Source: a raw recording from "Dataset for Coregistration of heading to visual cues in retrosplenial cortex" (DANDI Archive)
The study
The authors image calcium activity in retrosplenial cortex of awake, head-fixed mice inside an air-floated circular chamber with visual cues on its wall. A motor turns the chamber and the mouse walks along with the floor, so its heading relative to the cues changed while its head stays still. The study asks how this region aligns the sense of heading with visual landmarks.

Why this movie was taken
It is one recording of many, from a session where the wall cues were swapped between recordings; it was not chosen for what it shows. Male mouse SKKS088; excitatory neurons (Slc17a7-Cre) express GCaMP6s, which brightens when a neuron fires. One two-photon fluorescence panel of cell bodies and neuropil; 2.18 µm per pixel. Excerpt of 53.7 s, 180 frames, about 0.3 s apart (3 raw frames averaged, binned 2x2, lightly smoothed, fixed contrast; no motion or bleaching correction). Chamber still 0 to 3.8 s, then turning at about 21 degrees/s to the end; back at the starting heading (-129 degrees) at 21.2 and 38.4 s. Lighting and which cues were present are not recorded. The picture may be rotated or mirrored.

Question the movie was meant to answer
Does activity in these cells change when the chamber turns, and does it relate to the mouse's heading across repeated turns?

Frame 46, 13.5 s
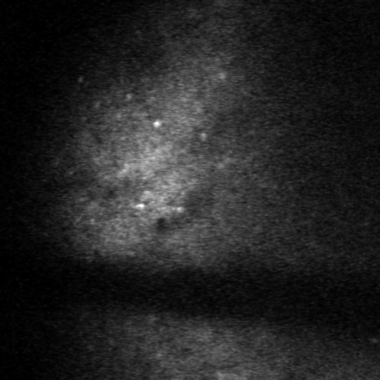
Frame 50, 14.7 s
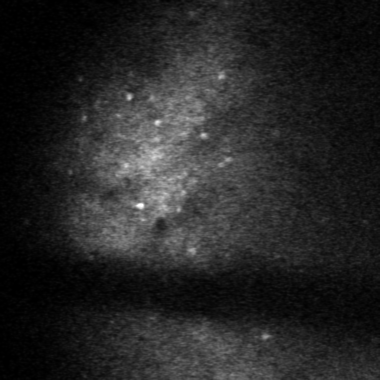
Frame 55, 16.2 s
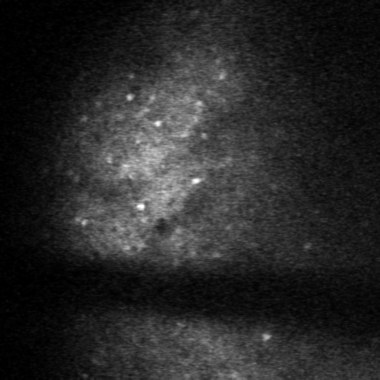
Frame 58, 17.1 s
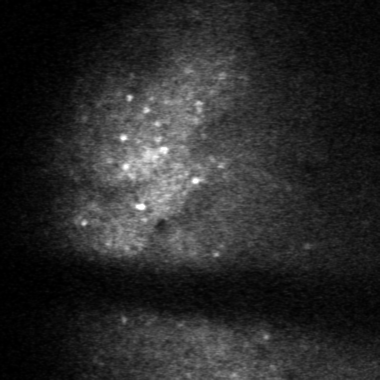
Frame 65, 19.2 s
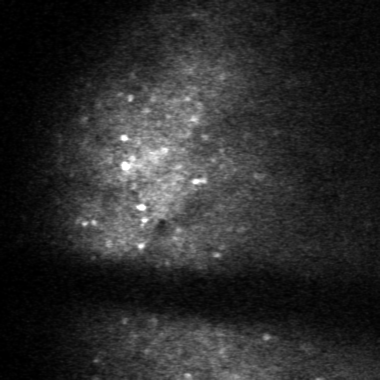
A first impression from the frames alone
Leading neurons of the first bout reassemble as a group about two laps later, after a silent lap between. Seen: the sites that dominate about 14 to 29 s are faint or lost by about 33 s and stay so while other cells fire. Then the cell near the vessel and the lateral mid-bank soma reappear together by 43.8 to 44.4 s, a faint spot returns at the companion's site at 48.9 to 50.4 s, and a soma at or beside the near-saturated cell's site comes on by 50.4 s. Measured by eye against the vessel notch, that last site differs from the first-lap one by only about 3 to 5 µm, so part of the 6 µm offset in the notes may be tissue shift. Inference: this looks like one ensemble being re-entered, not cells returning independently. The headings differ for the first two cells but are only roughly 15 to 30 degrees apart for the last, so a slow internal state fits best. Firing on alternate passes is a wilder option that three laps cannot test. A return to the earlier focal plane could also reveal the same group together.

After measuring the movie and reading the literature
Two of four named neurons clearly return
Of four brain cells said to light up together again after a quiet turn of the chamber, only two clearly do; a third is probably a different cell next door, the fourth does not clearly return, and one short movie cannot show whether the two are linked.

The tests that would decide this claim, correlation over the full session, a depth stack, and walking and pupil records, cannot be run on this excerpt. What can be measured supports less than was claimed.

The first reader saw four retrosplenial neurons lead a bout at about 14 to 29 s, fall silent for a turn, and return as a group. Two of the four clearly do. The cell beside the vessel and the lateral cell keep the same centre to within half a pixel, are at background at about 37 to 42 s, and brighten again at 43.2 to 44.1 s. The companion stays at background, apart from a one-SD blip at 48.9 to 50.4 s. The late bright soma lies 7 to 8 µm from the near-saturated cell, twice the offset judged by eye, while the two reference cells hardly move. I infer a neighbour; the same cell cut at another depth is not excluded.

Nor does the bout return widely: 21 or 22 of its 25 strongest sites stay dark, depending on ranking. Whether the returners exceed chance is unsettled. With the reader's silent window 2 of 95 sites return against 2.1 expected, but that count misses the lateral cell, and planted groups of four were found in only 2 of 30 runs. With the window set after the fact to the real silence, 5 of 95 return against 2.5 (p = 0.077), one of them the misidentified window. One of three overlap thresholds is nominally above chance (4 vs 1.3, p = 0.03). The two cells correlate at 0.77 to 0.79, yet 24% of strong bout-one pairs do as well. Five other movies show no excess, by the same weak test.

Focus is a poor account but not closed: late background texture matches 36-43 s at 0.79, 24-29 s at 0.67 and 16-24 s at 0.64. The late population likewise correlates 0.43 with the middle lap and 0.37 with the end of the bout, so it favours neither strongly. Onset headings differ. Three of four vessel-cell onsets coincide with image jumps, while the fourth does not and several jumps bring no rise; movement is a possible, untested cause.

In the passages I read the paper does not describe such returns. Co-active cells firing again are known from visual cortex (PMC8376248). What remains is two cells firing twice in a short excerpt.

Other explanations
1. Movement or startle drive to V: about 0.25 as a contributor (overlaps the best explanation). For: 3 of 4 V onsets (7.2, 13.5, 44.1 s) fall within a frame of an image jump; p = 0.006, post hoc. Against: the fourth onset (52.2 s) has none; of 9 jump clusters V rises at 3, does not at 9.6 and 50.1 s, and is already bright at four others; L shows no link (p = 0.25); 9% of ROIs pass p<0.05. A brief axial shift is not excluded.
2. True ensemble re-entry or slow internal state: about 0.12. For: V-L correlation, p = 0.077 and p = 0.03 counts above. Against: 2 of 4 named members and 21-22 of 25 strong sites fail.
3. Return to the earlier focal plane: about 0.07. Against: texture at 48-53 s matches 36-43 s (0.79) better than 16-24 s (0.63-0.64). For: it matches 5-12 s at 0.72 and 24-29 s at 0.67, and texture may include activity, so some drift in depth is possible.
4. Heading tuning: about 0.03. Against: L onsets differ by 151 degrees and V's second and third by 76; median one-lap-lag correlation -0.27.
5. The late soma is the NS cell cut at another depth: about 0.2 for that one site; the offset is under a soma width.
6. Alternate-lap firing: untestable with three laps.

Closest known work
Nearest: PMC8376248 (opened, passages): co-active ensembles in awake mouse visual cortex recur across sessions and days, against shuffles. Same: co-active excitatory cells firing together again. Differs: visual cortex, many repeats, tested groups; here two cells, two bouts. Left as new: nothing shown; only an untested two-cell example in retrosplenial cortex.
PMC10781645 (opened, passages): minute-scale entorhinal sequences not tied to laps; similar sequences not seen in parasubiculum or visual cortex.
PMC5557927 (opened, passages): retrosplenial sequences repeat lap by lap, but locked to position.
PMC7438634 (opened, abstract and one Methods passage): locomotion modulates retrosplenial neurons.
PMC7318612 (opened, passages): axial shifts of microns change apparent activity, mainly in boutons.
PMC6013279 (not opened; abstract): retrosplenial memory ensembles.

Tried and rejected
A check failed on a library argument; replaced by FFT cross-correlation, agreeing with the first estimate at r = 0.998/0.996. Repeated frames excluded; pixels at 250 or above masked in position fits. My first fixed-window chance test was over-read: a check shows it left out L and has little power, so I no longer use it as proof of chance. My earlier contrast with the middle lap was also one-sided: the 48-53 s population vector correlates 0.43 with 33-43 s, 0.37 with 24-29 s and 0.20 with 16-24 s. Searches for lap-count or alternate-lap coding gave nothing close.
Processing: 3-frame averaging and binning blur onset order below about 0.3 s and could merge close cells, and display saturation hides V and NS peaks; they cannot make V and L vanish for 6 s and return. Excerpting to 53.7 s is the main limit: it leaves two bouts and could by itself make a chance repeat look like a pattern. No maximum projection was used for the measurements of named cells.

